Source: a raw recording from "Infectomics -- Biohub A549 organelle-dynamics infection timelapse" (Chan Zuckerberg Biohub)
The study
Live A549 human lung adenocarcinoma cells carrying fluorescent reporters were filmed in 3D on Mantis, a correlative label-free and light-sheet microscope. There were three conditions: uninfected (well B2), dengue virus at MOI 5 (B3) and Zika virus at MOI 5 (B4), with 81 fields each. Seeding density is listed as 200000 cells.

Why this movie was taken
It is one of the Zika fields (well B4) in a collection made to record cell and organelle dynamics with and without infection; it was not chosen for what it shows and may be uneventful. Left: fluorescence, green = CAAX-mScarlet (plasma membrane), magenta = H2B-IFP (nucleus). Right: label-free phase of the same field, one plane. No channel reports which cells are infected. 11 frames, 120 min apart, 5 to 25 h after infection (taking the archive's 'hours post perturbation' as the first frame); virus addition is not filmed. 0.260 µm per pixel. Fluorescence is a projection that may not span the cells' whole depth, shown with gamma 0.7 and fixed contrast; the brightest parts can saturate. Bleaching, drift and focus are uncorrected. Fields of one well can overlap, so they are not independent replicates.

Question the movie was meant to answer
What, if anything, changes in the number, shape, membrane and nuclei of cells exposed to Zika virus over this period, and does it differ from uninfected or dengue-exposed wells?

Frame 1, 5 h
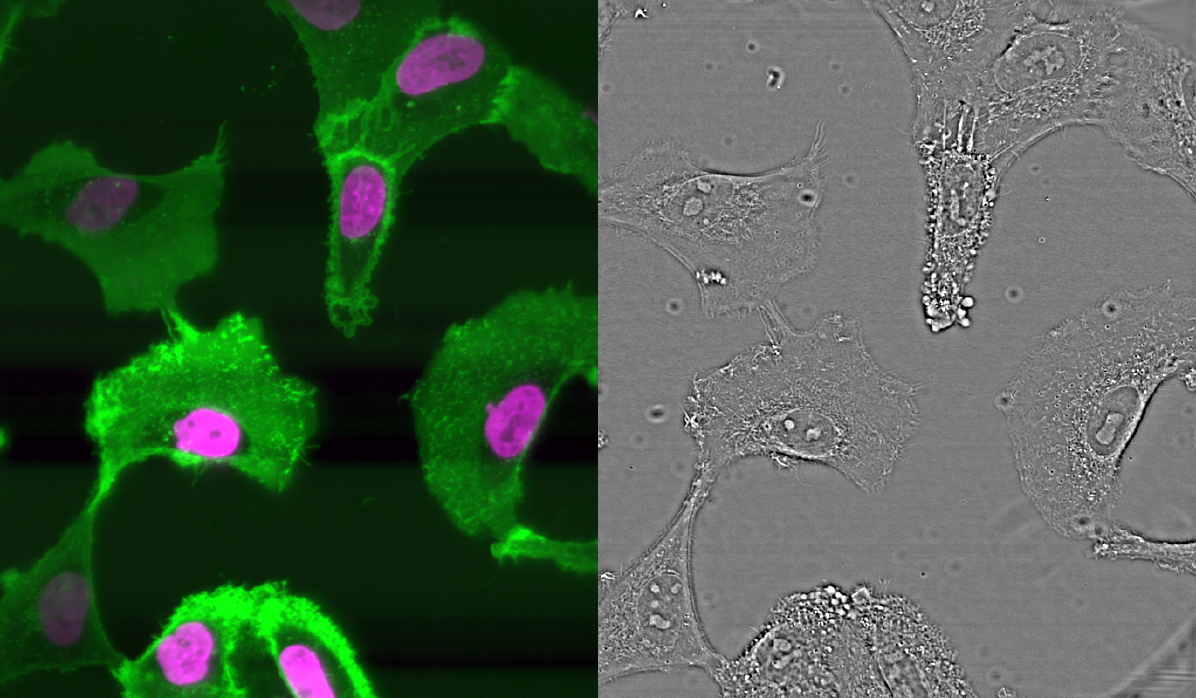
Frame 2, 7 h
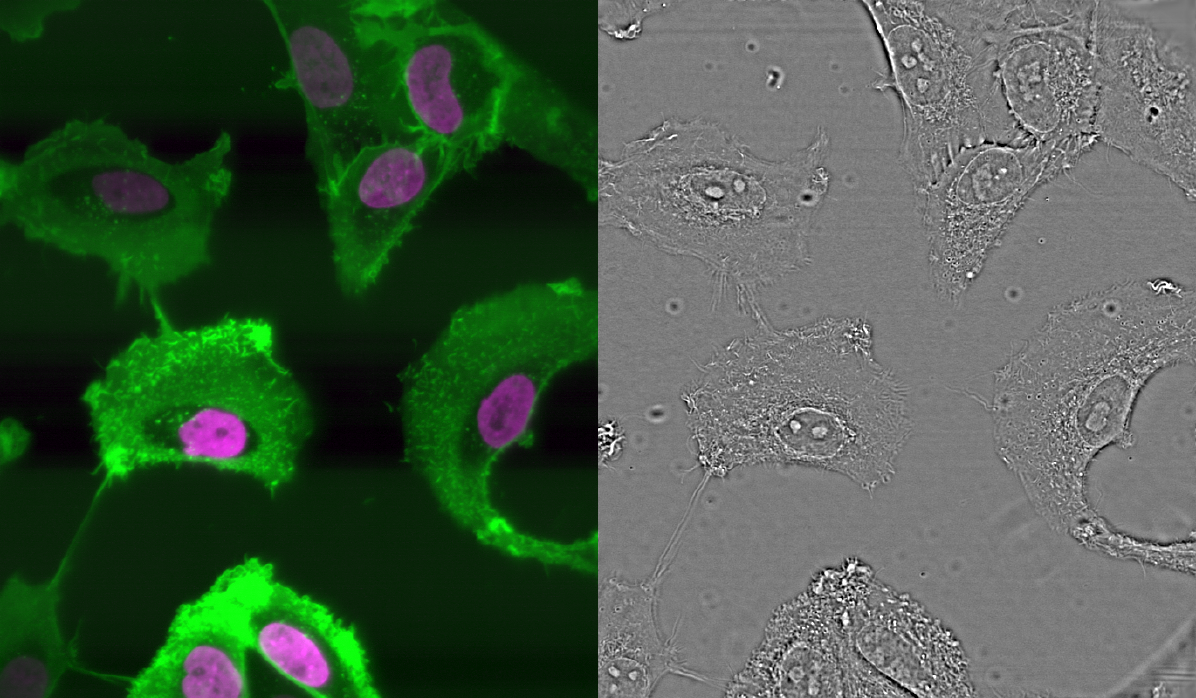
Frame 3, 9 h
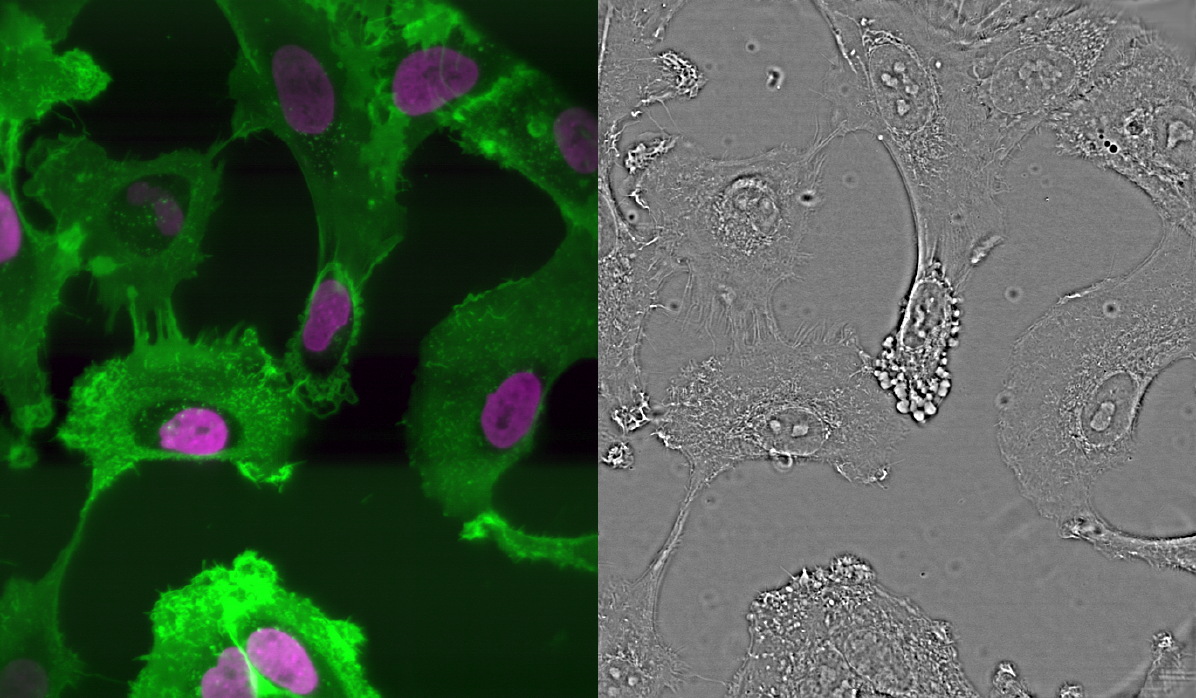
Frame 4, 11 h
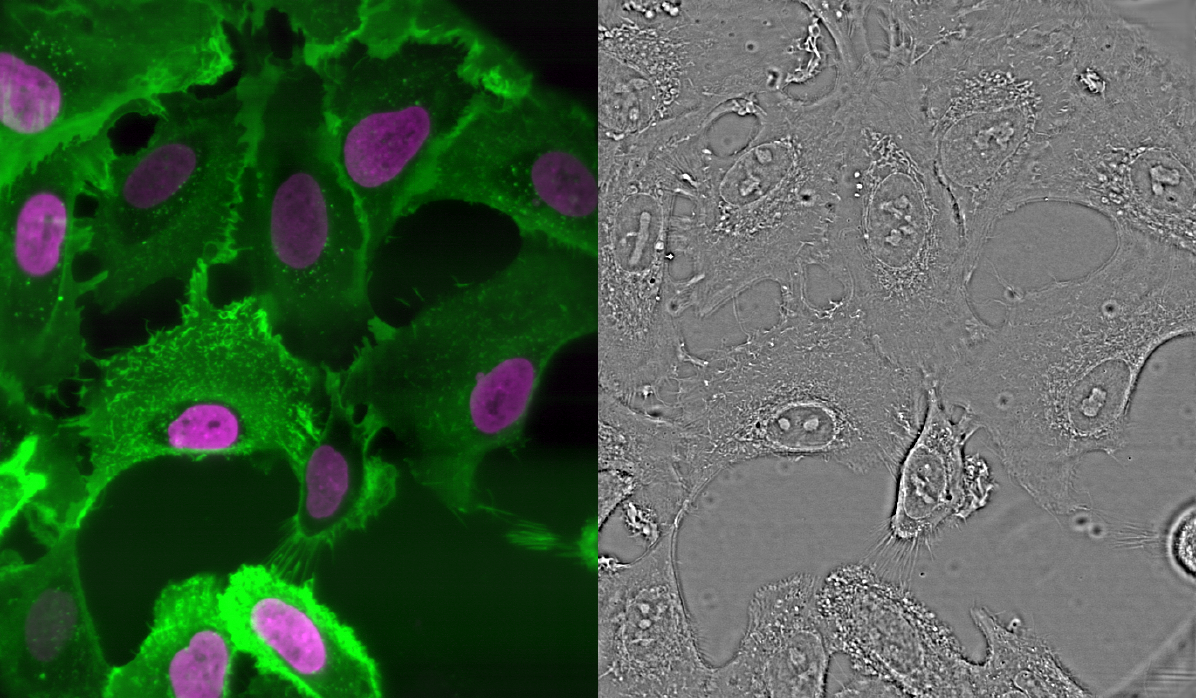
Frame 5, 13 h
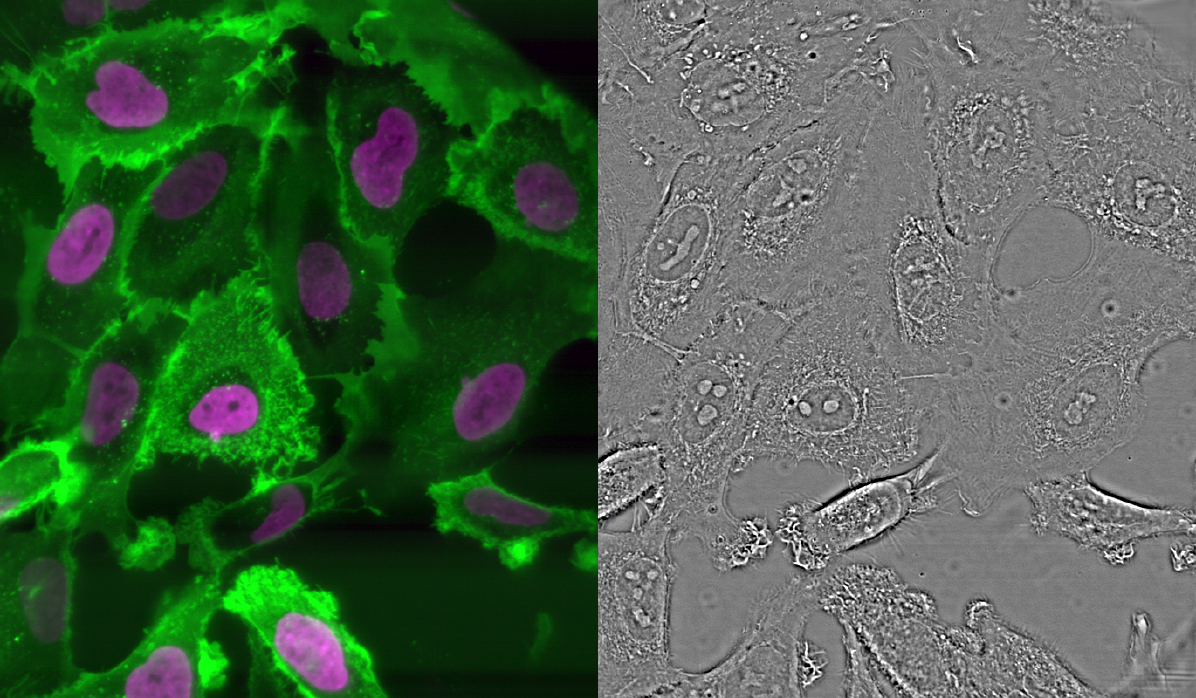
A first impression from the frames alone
A probable micronucleus travels in one direction around its nucleus. Seen: the body lies at one pole at 5-11 h, at the lower edge at 13-15 h, on the opposite side at 17-21 h, and clear of the nucleus at 25 h, with no obvious reversal between samples. The line joining the two nucleoli never turns through the vertical as a rigid half-turn of the nucleus would require, although a turn between frames could be missed. Inference: the body slides around the nucleus, carried by perinuclear actin flow or by microtubule motors, as the cell's taut rear becomes a spreading edge. The cell does not divide in 20 h, which would fit arrest after an earlier faulty mitosis but does not show it.

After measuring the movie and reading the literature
A micronucleus slides halfway around its nucleus
In one Zika-exposed lung cancer cell (1 of 1 followed here; 0 of 5 other movies showed the like), a small DNA-containing body beside the nucleus moved about half-way round the nuclear edge in 14 hours, and the nucleus did not turn with it enough to explain this.

One cell, one body: that is the whole sample. What moves the body, whether it has a lamin coat or thin stalk, and whether the motion is directed could not be tested with this movie.

What is seen is solid. At 5-11 h the body lies against a lobed left pole of the nucleus and does not advance; it even slips back slightly. From 11 h it passes along the lower edge, round the right pole and to the upper right, and at 25 h stands clear behind a dark gap. Its angle changes by about 190 degrees in 14 h.

The decisive test is whether the nucleus carried it. The nucleus turned about 45 degrees the same way up to 17 h and then turned back, so it helped for part of the journey, but its net turn was only 10-15 degrees the other way. The result holds with the nucleoli masked out, and deliberately rotated images show that a half-turn would have been recognised. The body's place relative to chromatin texture changes, so it was not rigidly attached. The one weak step, 17-19 h, leaves an uncertainty of about 15 degrees.

I read the body as an interphase micronucleus or a bud that came free: about 3 µm across, brighter than the nucleus. This is inference. Its measured signal share varies from 2.9 to 5.0%, and its link to the bright lobe at 5-11 h rests on position. From 13 h alone there are still about 155 degrees of relative movement.

Projection cannot make a body shift sideways against nuclear texture. It can hide a thin link, hide height, and let a body above or below the nucleus look as if it touches the rim; brightness in overlap is unusable. Display scaling affects intensities, not angles. Two-hour gaps hide reversals.

Movement begins as the taut lower edge becomes a spreading edge, which suggests drag by the cytoplasm, but this is one coincidence. The organelle-rich zone drifted the opposite way (weak). Arrest and earlier faulty mitosis are untested.

None of five other movies showed a resolved half-circuit. Of five other bodies zoomed, three were registered, mostly ambiguously, so this is weak absence. Micronuclei and buds occur in uninfected and dengue wells, so no Zika effect is claimed.

The record has no paper. The nearest opened work, PMC2851613, filmed formation and persistence of micronuclei in H2B-labelled HeLa cells. The passages read there, and in PMC7502055, PMC9968706 and PMC3206950, do not report movement round the nucleus. What remains new is one example separated from nuclear rotation, of modest interest.

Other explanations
1) Whole-nucleus rotation carrying a rigidly attached bud (under 3%): the body's angle relative to chromatin texture changes, which rules out rigid attachment however far the nucleus turned between frames; net texture turn is -10 to -15 degrees. 2) Nuclear roll out of plane (under 3%): the same texture and both nucleoli persist. 3) Two objects, one resorbed at 11 h and another appearing by 13 h (about 10%): even so, 13-25 h gives about 155 degrees relative to the nucleoli. 4) Bud on a long or mobile chromatin tether below detection (about 10%): no stalk visible at 25 h, but a thin one cannot be excluded. 5) Random wandering that looks directed (about 35% as a description of the motion): seven same-sign steps have a two-sided chance of about 1.6%, but the cell and window were selected and the earlier steps go slightly backward. 6) Debris or engulfed apoptotic fragment (about 7%): possible, since fragments occur in other movies. 7) Zika effect: not shown; micronuclei and buds occur in uninfected and dengue movies and no channel reports infection.

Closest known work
Nearest opened: PMC2851613 (passages): time-lapse of HeLa H2B-GFP; micronuclei form after mitosis from lagging chromatids or bridges and persist up to a cell cycle, and buds also form in interphase. Same kind of body and reporter; the passages read do not report position around the nucleus. Also opened by passages: PMC7502055 and PMC9968706, micronucleus fate, mainly persistence or reincorporation, no positional tracking in passages read; PMC3206950, interphase budding into a cytoplasmic bleb with a chromatin stalk and lamin break, whereas no bleb or stalk is seen here; PMC8080619, review of rupture, sliding not discussed in passages read. Abstract only: PMC2850381, motors at nuclear pores in G2. What is left as new: one worked example in which relative motion of a micronucleus around its nucleus is separated from nuclear rotation. Papers were not read whole, so a supplementary movie could already show it.

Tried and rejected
Nuclear mask without hole filling gave wrong 15-17 h geometry, corrected in a check. Registration centred on that mask was ambiguous at 17-19 h; recentring on the nucleoli resolved it. CAAX-dark zone direction was erratic and not used. In other movies registration was often ambiguous; large relative turns it printed (211 degrees in the uninfected cell, from choosing -170 at r 0.66 over -15 at 0.59; 126 degrees in a dengue daughter cell, same kind of ambiguity) were neither accepted as repeats nor taken as exclusions. Ten searches found no paper on micronuclei circling the nucleus in interphase.

